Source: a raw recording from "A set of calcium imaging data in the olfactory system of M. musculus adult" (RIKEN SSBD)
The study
In vivo two-photon GCaMP imaging of the adult mouse olfactory system (sensory neurons, their axon terminals in glomeruli, and mitral/tufted cells), comparing activity during nasal airflow and during odors at several dilutions.

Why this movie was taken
It is one trial of a concentration series that also includes amyl acetate, ethyl hexanoate 1:100 and a blank. A tracheotomized mouse is artificially sniffed, one cycle per 0.6 s (inferred). GCaMP3 (brighter when calcium rises) is in mitral/tufted cells, probably dendrites in glomeruli (inferred). Odor: ethyl hexanoate 1:2700, read from the file label. Stimulus times are not recorded; onset near 55 s is inferred from sampled trials of the series. Both panels show the same 501 x 24 µm strip. Top: gray fluorescence, lightly smoothed. Bottom: dF/F against the mean of 48-53 s, blurred 4 µm: black no change, red +30%, yellow +80%, white +150% or more, blue -25%, cyan -50%. 198 frames, 0.111 s apart, each the mean of 3 scans, cover 48.0-69.8 s of a 73 s recording. No motion or bleaching correction; detector offset not subtracted. Nobody chose it for its content; it may be uneventful.

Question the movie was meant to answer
Does mitral/tufted calcium signal change during this dilute odor trial, and if so where, when and in which direction?

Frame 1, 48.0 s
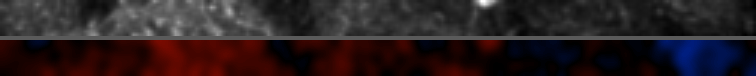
Mitral and tufted cells are the olfactory bulb's output neurons. Each normally sends its apical dendrite into a single glomerulus, where axons of sensory neurons sharing one odorant receptor release glutamate onto it. Periglomerular and short-axon cells shape that input within and between glomeruli, so an odor can excite some glomeruli and suppress others. Airflow matters too: in other work, sensory neurons respond to nasal pressure, and artificial sniffing alone can drive rhythmic bulb activity. This trial asks whether dilute ethyl hexanoate, expected near 55 s, shifts that ongoing activity.

The network is now in its pre-odor state, and its activity is not uniform. GCaMP3 fills finely textured neuropil, probably dendritic tufts, in patches separated by darker gaps that may be glomerular borders; the compact bright spot near the middle could be a cell body or a thick dendrite cut in cross-section. The brightest patch sits nearly 10% above its own 48–53 s mean, while a dim patch near the opposite end sits below its mean, by about a tenth at its core. Because odor is not yet expected, these offsets probably reflect sniff-coupled or spontaneous calcium fluctuations, though slight tissue movement could contribute, and one frame cannot show a rhythm.

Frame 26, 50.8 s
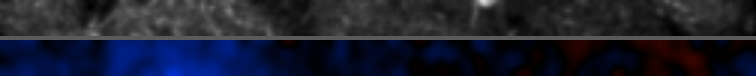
Before the expected odor, tuft calcium in the brightest patch beats with the sniff: it rises to 8–10% above its mean and falls 8–12% below it every 0.60 s, for nearly five cycles without a miss, and is about 11% below now. This is probably airflow-locked drive: each sniff releases a burst of sensory-axon glutamate, then calcium decays. In other work, sensory neurons' sensitivity to nasal pressure is the main source of such breathing-locked bulb activity (PMC8007577).

Glomeruli share the rhythm but not its size or timing. The neuropil next to the brightest patch swings only about 3–4%, whereas the dim patch at the opposite end swings about 5% and runs roughly 0.2 s behind, a third of a cycle. That is a delayed sniff phase rather than counter-phase inhibition, and it is hard to get from a shared tissue shift. The dendrites stay in register to within a fraction of a micrometer, although movement in depth remains possible.

The compact bright spot keeps nearly steady fluorescence and has a thin process, favoring a cell body with a dendrite over a cut dendrite.

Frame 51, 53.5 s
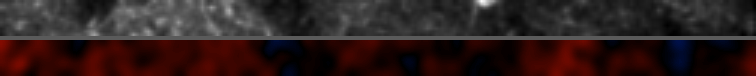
The tufts are still in their pre-odor rhythm. Calcium in the brightest patch peaks about 9–10% above its mean at 51.1, 51.65, 52.2, 52.9 and 53.4 s, with troughs 7–13% below between them, so every sniff gets a response of about the same size. The slower wave seen in widely spaced frames is only sparse sampling of this 0.6 s beat.

The current rise reaches more patches, including one beyond the cell body at about 7% above its mean, but stays within baseline swings, so it is no evidence of early odor drive. At 52.6 s most patches reach their sniff troughs together, the brightest about 13% below its mean and the others only 3–4%. The far-end patch keeps trailing by about 0.2 s: it is high at 51.2–51.3 s as its neighbors decline and low at 52.8–52.9 s as they recover. Each glomerulus therefore seems to have its own sniff phase, probably set by its sensory neurons' airflow response or by local inhibition.

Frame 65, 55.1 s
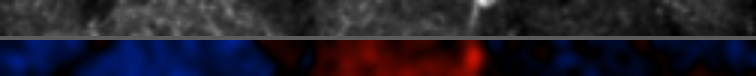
Calcium is beginning to rise in one glomerulus-sized patch, the neuropil between the cell body and the dark gap beside the brightest patch. It was near or below its mean at 54.3–54.5 s and again at 55.0 s. By 55.1 s its tufts are up about 8%, just beyond their baseline swings, and the thin process by the cell body is up nearly 20%, with the rise stopping sharply beside it. The process also flickered up by about 9% at 54.9 s but fell back at once, so that is no earlier onset. Sniff phase does not explain the present rise, because 54.4–54.5 s falls at a similar phase without one. Timing and confinement suggest the first odor drive from sensory axons, with the process probably a dendrite joining that patch. One frame is not proof.

The brightest patch keeps its rhythm: about 11% low at 53.8 s, 10% high at 54.1 s, 12% low at 54.4 s. Its present dip of 8–10% stays within baseline swings, so suppression is not shown. Such quick falls do not require movement, since GCaMP3 itself can release calcium with a half-time of roughly 0.13 s at body temperature (derived from PMC4630588).

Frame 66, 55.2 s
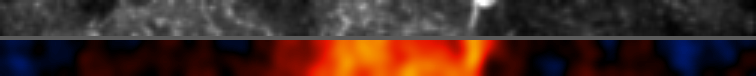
Dendritic tufts across one glomerulus are now loading with calcium together, and the cell body at its edge joins them. The patch climbs from about 8% to 45% above its mean in 0.11 s, with spots from about 25 to 60%, well beyond its baseline swings. The cell body, flat until 55.1 s, jumps to nearly 40%, and its process reaches almost 60%. The texture stays in register, so movement cannot easily explain the rise, and odor-driven glutamate release from sensory axons becomes the likeliest cause. Calcium probably enters through NMDA receptors and voltage-gated channels; in other work, external tufted cells relay excitation to the output neurons (PMC7304284) and gap junctions couple them (PMC12637039), which may help recruit a whole glomerulus.

The cell body's simultaneous rise suggests that its dendrite belongs to this glomerulus. The strongly active zone spans about 105 µm, plausible for one glomerulus, and ends sharply at the process but fades into the opposite gap.

The brightest patch returns from its dip to a few percent above its mean. It shows neither odor excitation nor clear suppression yet.

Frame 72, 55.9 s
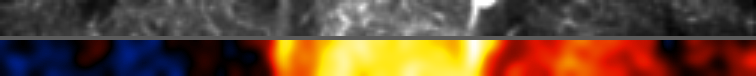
Odor drive is now building sniff by sniff and recruiting a second patch. The first glomerulus jumps to about 75–85% above its mean at 55.3–55.4 s, sags slightly by 55.6 s, then steps to about 95% by 55.9 s. The steps are about one 0.6 s cycle apart, which fits a fresh burst of sensory-axon glutamate arriving before the calcium signal from the last has decayed. The cell body climbs with it, to more than 90%, and its process climbs highest, to nearly 130%. A second thin process emerges in the opposite gap and reaches about 70%, probably another responding dendrite; the active zone therefore reaches it, rather than simply fading into the gap.

Beyond the cell body, tufts rise weakly to 10–15%, sag at 55.6 s, then reach about 35%. This probably marks a less sensitive glomerulus crossing threshold one sniff later.

The formerly brightest patch begins to lose its sniff peaks. It reaches only 3% above its mean at 55.3 s and 2% below at 55.75–55.9 s, where earlier sniffs reached 9–11% above, while its 55.6 s trough of about 10% is no deeper than before. Suppression thus first appears as missing input or inhibition at the peaks.

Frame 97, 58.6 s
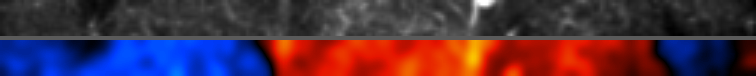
Odor drive has passed its peak and declines sniff by sniff, while the formerly brightest patch is now suppressed. Its sniff peaks sit 11–12% below its mean at 57.6 and 58.3 s, phases that were high before odor, and its present trough lies 23–28% below, deeper than the 10–14% baseline troughs. The tufts beyond its bordering gap are also depressed, by about 10% at peaks and 15% in troughs. In-register texture and a sharp border with excited tufts argue against movement alone. Lateral inhibition through short-axon and periglomerular cells is possible, but weaker sensory input is at least as likely: in other work, suppressed mitral/tufted calcium nearly always came with reduced glutamate input to the same glomerulus (PMC8059884).

The first glomerulus's peaks fall from about 96% to 81, 72, 65 and 62%, and it is near 33–35% now, in a sniff trough. Sensory adaptation or feedback inhibition could cause the decline. The second glomerulus holds its peaks near 45% through 57.7 s before easing to about 40%, so the two decline differently. Both processes stay above their neighboring neuropil. The latest drop coincides with a sniff trough across the strip, so it does not establish odor offset.

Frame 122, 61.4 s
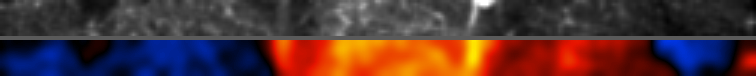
Odor drive persists with the sniff rhythm riding on it, but it is slowly weakening. The first glomerulus peaks about 56% above its mean at 58.9 and 59.5 s and about 50% at 60.1, 60.7 and 61.4 s, while its troughs sink from 33% at 58.6 s to about 20% at 61.1 s. Each inhalation therefore probably still delivers fresh glutamate, on top of a gradual loss through sensory adaptation or feedback inhibition. The 33–35% at 58.6 s was a sniff trough.

The suppressed glomerulus rises and falls in step, with peaks 10–12% below its mean and troughs 22–24% below. Its swing is nearly as large as before odor, so inhibition or reduced input lowers its activity without abolishing its rhythm.

The second glomerulus keeps peaking, about 0.1 s after the first, at 38–41% until 59.6 s and 32–33% at 60.2 and 60.8 s. Its newest response is much smaller, about 19%, while the first glomerulus still refills. A less sensitive glomerulus would fail first as odor declines, so this could be the first hint of odor offset. The far-end patch dips further, to about 11% below its mean; uniform movement could not produce such different courses.

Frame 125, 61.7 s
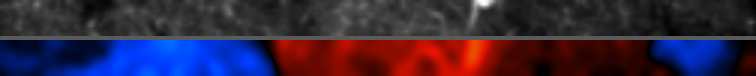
Calcium is draining from the tufts within one sniff cycle, probably as sensory-axon glutamate release pauses and pumps and exchangers clear the dendrites. The first glomerulus falls almost evenly, from about 51% above its mean through 39% and 27% to roughly 19%, while its process stays higher, near 40%. The second glomerulus sinks to about 6%. This half-cycle fall belongs to the fast sniff rhythm, and is quick but possible for GCaMP3.

The suppressed glomerulus falls in step, from about 9% to 24% below its mean. It and the first glomerulus lose a similar fraction of their fluorescence, about a sixth to a fifth, so a shared focus shift could contribute. But the far-end dim patch barely changes, and tufts beyond the gap bordering the suppressed glomerulus recover toward their mean by 61.7 s, so a uniform shift cannot explain everything. The first glomerulus is slightly below its earlier troughs and the second well below its own, perhaps a weakening response, but one trough does not show odor offset.

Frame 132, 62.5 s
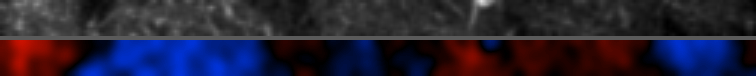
The first glomerulus is losing its odor drive. Its tufts fall from about 19% above their mean at 61.7 s to 7% by 61.9 s, and from 62.2 s they sit at or a few percent below it. The sniff near 61.9 s brings no refill, and the next has restored nothing by 62.5 s. The cell body loses its signal too, from about 30% to its mean or slightly below by 62.3 s. Sniffing continues, because tufts beyond the suppressed glomerulus's gap peak at 61.9 and 62.5 s on schedule. Odor removal is therefore the likeliest cause, with calcium pumps and exchangers clearing what remains.

The suppressed glomerulus has not been released; its suppression deepens. It nearly misses the 61.9 s sniff, staying about 21% below its mean where earlier peaks reached 6–12% below, sinks to almost 30% below at 62.2–62.3 s, and recovers only to about 16% below now. Falling input or inhibition that outlasts the odor could explain this. Tufts beyond its gap do the opposite: depressed during the odor, they now peak 8 and then 13% above their mean, perhaps a rebound. The second glomerulus rises slightly at 61.9 s and keeps a weak elevation, as does the process.

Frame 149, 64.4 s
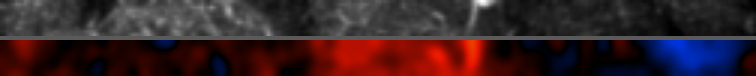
The suppressed glomerulus is being released, and its sniff rhythm is returning to the baseline range. Its troughs lift from 27% below the mean at 62.8 s to 19% and then 16% at 63.4 and 64.0 s. Its peaks climb from 16% below at 62.5 s to 6% below at 63.2 s, then 2% and 7% above at 63.7 and 64.3 s. Fading lateral inhibition or recovering sensory input could explain this.

The first glomerulus, after a low of about 6% below its mean at 62.8–62.9 s, also regains its sniff response: successive peaks reach about 5%, 10%, then 20%, with the process highest, while its tufts return near their mean between. In a no-odor trial of the same strip this glomerulus stays within about 1% of baseline over the same seconds, so its return to activity follows from the odor episode rather than drift. Residual odor, recovery from adaptation or rebound excitability could drive it.

The second glomerulus loses its weak elevation. Peaks beyond the suppressed glomerulus's gap ease from about 14% to 8%, ending their overshoot. The far-end patch stays about 12% below its mean with almost no rhythm, so not every region recovers.

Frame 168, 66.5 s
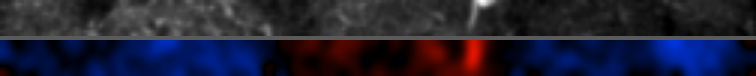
The bulb has settled back into sniff-locked activity, but the first glomerulus has not fully returned to baseline. The formerly suppressed glomerulus now swings from about 10% above its mean at 65.5 s to 10–15% below it at 65.8 and 66.5 s, matching its pre-odor range, so its suppression was reversible. Bleaching or a permanent focus change therefore cannot explain that suppression.

The first glomerulus peaks at about 20–25% at 64.4, 65.0, 65.5 and 66.1 s and falls close to its mean between. Its recovering sniff response has thus levelled off rather than kept growing. Residual odor or lingering excitability could keep these peaks raised. The process stays near 40% at 65.8 s while the tufts fall, perhaps because its calcium clears more slowly, though a small shift easily alters so thin a structure.

The second glomerulus slips to roughly 5–10% below its mean and stays there even during its neighbors' peaks. Delayed inhibition or reduced input is possible, as is slow local focus drift.

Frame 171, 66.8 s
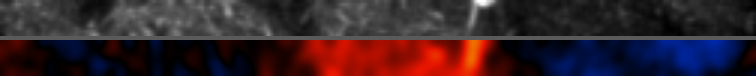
One sniff drives the two main glomeruli with different timing. The formerly suppressed glomerulus moves first, from about 10% below its mean to 5–8% above it by 66.6–66.7 s, but is back near its mean by 66.8 s. The first glomerulus is up only about 13% at 66.6 s, reaches 22% at 66.7 s and holds there, with its process near 45–50%. The rise comes one 0.6 s cycle after the 66.1 s peak, so this is the expected next sniff response, not a new odor event.

A shared tissue shift cannot by itself produce these different time courses. The order is not new either: before odor the first glomerulus already trailed its neighbor, by about 0.05 s, when its swings were much smaller. The lag is therefore probably a property of the two inputs, such as receptor type or airflow sensitivity, or of local inhibition, and larger or longer sensory input may now make it easier to see.

The second glomerulus stays about 5% below its mean and the far-end patch lower still, so neither visibly joins this sniff.

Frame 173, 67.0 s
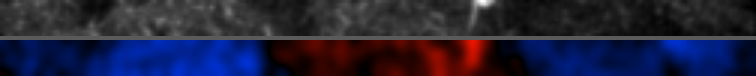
The tufts are now in the falling phase of the same sniff cycle, probably because sensory-axon glutamate release has paused while pumps and exchangers clear dendritic calcium. The formerly suppressed glomerulus, already past its peak at 66.8 s, drops to about 9% below its mean at 66.9 s and 15% below by 67.0 s, with tufts beyond its gap following. The first glomerulus holds its calcium slightly longer, then falls from roughly 22% above its mean to about 8%.

The trough is slightly deeper than the preceding ones, but a single cycle does not show renewed suppression. Once falling, both glomeruli lose signal at similar rates, so sniff-locked movement may contribute. The second glomerulus and far-end patch change little, though uncorrected detector offset could mute changes in such dim tissue.

The process falls from near 50% to about 20–25%, below its 40% two cycles ago at 65.8 s, which weakens my suggestion that its calcium clears consistently more slowly.

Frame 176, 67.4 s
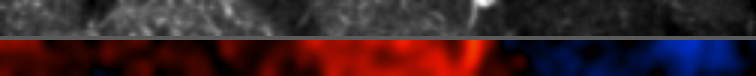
The next sniff is refilling the two main glomeruli in the same order as the last one. Tufts of the formerly suppressed glomerulus lead, climbing from 15% below their mean to about 3% below by 67.1 s, while the first glomerulus barely moves from roughly 8% above. By 67.3 s the former is about 7% above its mean and then levels off, whereas the first keeps loading to about 21% by 67.4 s. The deep trough at 67.0 s was therefore not renewed suppression.

A repeated lag makes chance or a uniform tissue shift less likely, though the glomeruli may differ in sensitivity to movement. Different receptor types, with earlier airflow-driven or later residual-odor input, could set this timing, as could local inhibition.

The process rises with its tufts to about 33%, supporting its membership in the first glomerulus. The second glomerulus and far-end patch stay below their means, with no clear sniff response.

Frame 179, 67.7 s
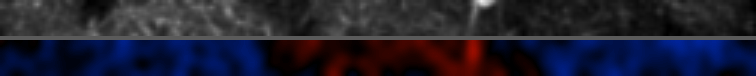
The two main glomeruli are emptying of calcium after the same sniff, and the formerly suppressed one again runs ahead. Its tufts drop from about 5% above their mean at 67.4 s to slightly below it at 67.5 s and 12% below at 67.6 s, then begin to recover by 67.7 s. The first glomerulus declines more gradually, from about 21% through 17% and 9% to near 5%, and is still falling when its neighbor turns upward. The offset therefore covers fall and trough as well as rise, so the whole sniff response seems shifted in time, probably by earlier sensory input or prompter feedback inhibition.

Unlike the last cycle, the fall rates differ here, which weakens a shared tissue shift. The leader loses about a sixth of its fluorescence in 0.2 s, which GCaMP3 can follow if little calcium is left to clear.

The process falls with its tufts, to about 15%. The second glomerulus dips slightly further, to 7–8% below its mean, a change too small to interpret.

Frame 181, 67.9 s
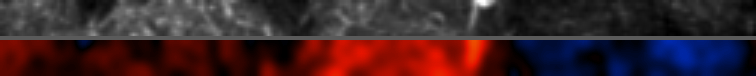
Another sniff is loading calcium into the two main glomeruli, in the staggered order seen in the last two cycles. Tufts of the formerly suppressed glomerulus make nearly their whole rise first, from about 7% below their mean to 5% above it by 67.8 s, then almost level off. The first glomerulus gains less in that step, from about 5% to 12%, and makes its larger jump afterward, to 22% by 67.9 s. A third repeat makes the lag dependable, probably set by input timing or local inhibition.

The first glomerulus's tuft peaks have eased only slightly, from about 26% at 65.6 s to 22%, but the process's peaks have dropped from about 50% to 34%. Slowly clearing residual odor therefore still fits, as does fading rebound excitability. A focal-plane change is less likely: in a no-odor trial of the same strip this glomerulus stays within about 1% of baseline at these times, while trials with other odors or strengths also raise it late.

The second glomerulus and far-end patch stay below their means, without joining.

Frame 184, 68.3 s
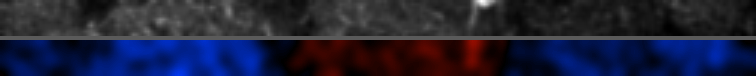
Calcium is draining from both main glomeruli after the same sniff, and the formerly suppressed one again goes first. Its tufts drop from about 6% above their mean to just below it by 68.0 s, while the first glomerulus barely moves from roughly 22%. Both then fall together, to about 14% below and 6% above their means by 68.3 s. The early lead fits sensory input that ends sooner there, or prompter feedback inhibition. Tufts beyond the bordering gap hold slightly longer before falling, so timing differs locally on that side too.

The formerly suppressed glomerulus has troughed this deeply before, at 67.0 s, and refilled one sniff later, so this is no sign of renewed suppression. The second glomerulus slips only from about 4% to 7% below its mean, a small sniff-phase dip that does not by itself show movement. The process drops with its tufts to about 13%, while the far-end patch hardly changes.

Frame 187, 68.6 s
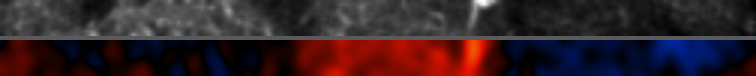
The next sniff is refilling the two main glomeruli, and the lag between them repeats for a fourth cycle. Tufts of the formerly suppressed glomerulus again move first, from about 14% below their mean to near it by 68.4 s. They peak about 6% above it at 68.5 s and are back near the mean by 68.6 s. The first glomerulus climbs more steadily, from about 6% to 9%, 17% and then 18%. In the last step one glomerulus falls while the other still holds, which favors separately timed sensory input or local inhibition over a shared tissue shift. The leader gains about 15% of its fluorescence in 0.11 s, a brisk rise that probably reflects a synchronous burst of glutamate release at the start of the sniff.

Tufts beyond the bordering gap rise too and hold longer than the leader. The process reaches nearly 40%. The second glomerulus barely recovers from its dip, staying 4–7% below its mean, and the far-end patch also stays low.

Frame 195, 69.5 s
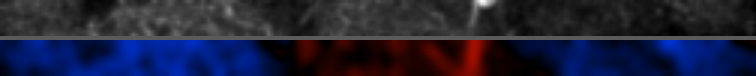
The two main glomeruli run through one more complete sniff response and are emptying again, keeping their staggered order for a fifth cycle. Tufts of the formerly suppressed glomerulus bottom out about 14% below their mean at 68.8 s and recover to 6% below by 68.9 s, while the first glomerulus is still draining to about 4% above its own. The leader then jumps to about 6% above its mean at 69.0 s, before the first glomerulus makes its larger rise, to 21% by 69.1 s. By 69.5 s they sit about 13% below and 5% above their means.

The leader's troughs have all reached 12–15% below its mean since 67.0 s, the range it showed before odor, so its sniff response is steady and no suppression is returning. The first glomerulus's peaks, at 18–22% over the last three sniffs, are slightly lower than near 65 s, which leaves room for slowly clearing odor as well as fading rebound excitability. The process follows its tufts, from about 38% to 19%. The second glomerulus and far-end patch stay below their means, without a clear sniff response.

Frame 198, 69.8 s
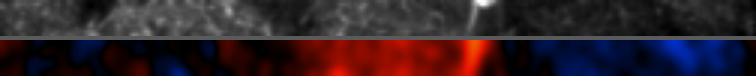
The movie ends with the sniff response filling the two main glomeruli in the same staggered order, for a sixth cycle. Tufts of the formerly suppressed glomerulus jump from about 13% below their mean to near it by 69.6 s, peak about 7% above at 69.7 s, and are back near the mean by 69.8 s. The first glomerulus loads more slowly, from about 5% to 8%, 16% and 17%, and the process reaches about 36%. This nearly repeats 68.3–68.6 s, as expected of a steady 0.6 s rhythm.

Overall, probable odor drive from about 55 to 62 s excited the first glomerulus and its cell body strongly and the second weakly, while reversibly suppressing their neighbor. A no-odor trial of the same strip shows none of these three changes, which supports odor as the cause. The first glomerulus still peaks above baseline, unlike in that trial, so residual odor or rebound excitability is likelier than focus drift. The second stays about 5% below its mean. The far-end patch stays about 11% below its own, but it also dims without odor, so its loss cannot be assigned to the odor. Stimulus times remain inferred.

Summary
Mitral and tufted cells receive glutamate from odorant-specific sensory axons in glomeruli, while local interneurons adjust that input. Before odor, GCaMP3 signal in the brightest patch, probably one glomerulus, beat about 10% above and below its mean every 0.60 s with the sniff; other patches shared the rhythm with their own sizes and phases. From about 55.1 s, a neighboring glomerulus loaded calcium, stepping to about 95% above its mean by 55.9 s, together with the cell body at its edge. Tufts beyond the cell body followed one sniff later, peaking near 45%. The formerly brightest glomerulus lost its sniff peaks from 55.3 s and then sank, with troughs 22–24% below its mean during the odor period. The excited glomerulus's peaks declined from 96% to about 50% by 61.4 s, and it lost its elevation by 62.2 s. The suppressed glomerulus sank deepest just then, almost 30% below, and recovered its pre-odor range by about 64–65 s. Sniff responses in the first glomerulus returned from 63 s and peaked 17–26% above its mean from 64.4 s until the end.

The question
The movie, read with its blank, answers yes. Mitral/tufted calcium signal changes in both directions and in different places. It rises strongly beside the cell body from 55.1–55.2 s, and weakly beyond the cell body, with the 55.9 s frame showing both. It falls in the formerly brightest glomerulus, first as reduced peaks at 55.3–55.9 s and deepest at 62.2–62.8 s. The second glomerulus weakens from 61.4 s and the first returns to its mean by 62.2 s, while suppression fades by 64.4 s. In a no-odor trial of the same strip the two excited glomeruli stay near baseline and the suppressed one rises slightly, so airflow alone is an unlikely cause. Movement is unlikely too: the texture stays in register and the signs are opposite. Ethyl hexanoate as the cause remains inferred, because stimulus times are missing and this is one trial. The far-end patch dims without odor as well, so its late loss is not evidence of an odor effect.

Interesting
1. Suppression outlasted excitation and deepened as excitation ended: the first glomerulus was at its mean by 62.2 s, but its neighbor was still 27% below in the 62.8 s trough. Slowly fading lateral inhibition or reduced sensory input could explain this; in other work, suppressed mitral/tufted calcium nearly always came with reduced glutamate input (PMC8059884). Confidence in the timing is good, in the cause low. Image glutamate or sensory terminals in the same glomeruli, with GABA receptors blocked.

2. Sniff responses were staggered. The suppressed glomerulus led its excited neighbor by roughly 0.08 s over the late cycles, and already by about 0.05 s before odor; the far-end patch trailed by 0.2 s before odor. The lags are fairly certain, their origin in input timing or local inhibition less so. Record sniff pressure and image faster.

3. The first glomerulus lost its sniff response near 62–62.9 s, then peaked above baseline until the end. It does so after other odor trials too, but not in the blank, so focus drift is unlikely. Residual odor or rebound excitability remain; their balance is unknown. Compare longer recordings, with an odor sensor at the nose.

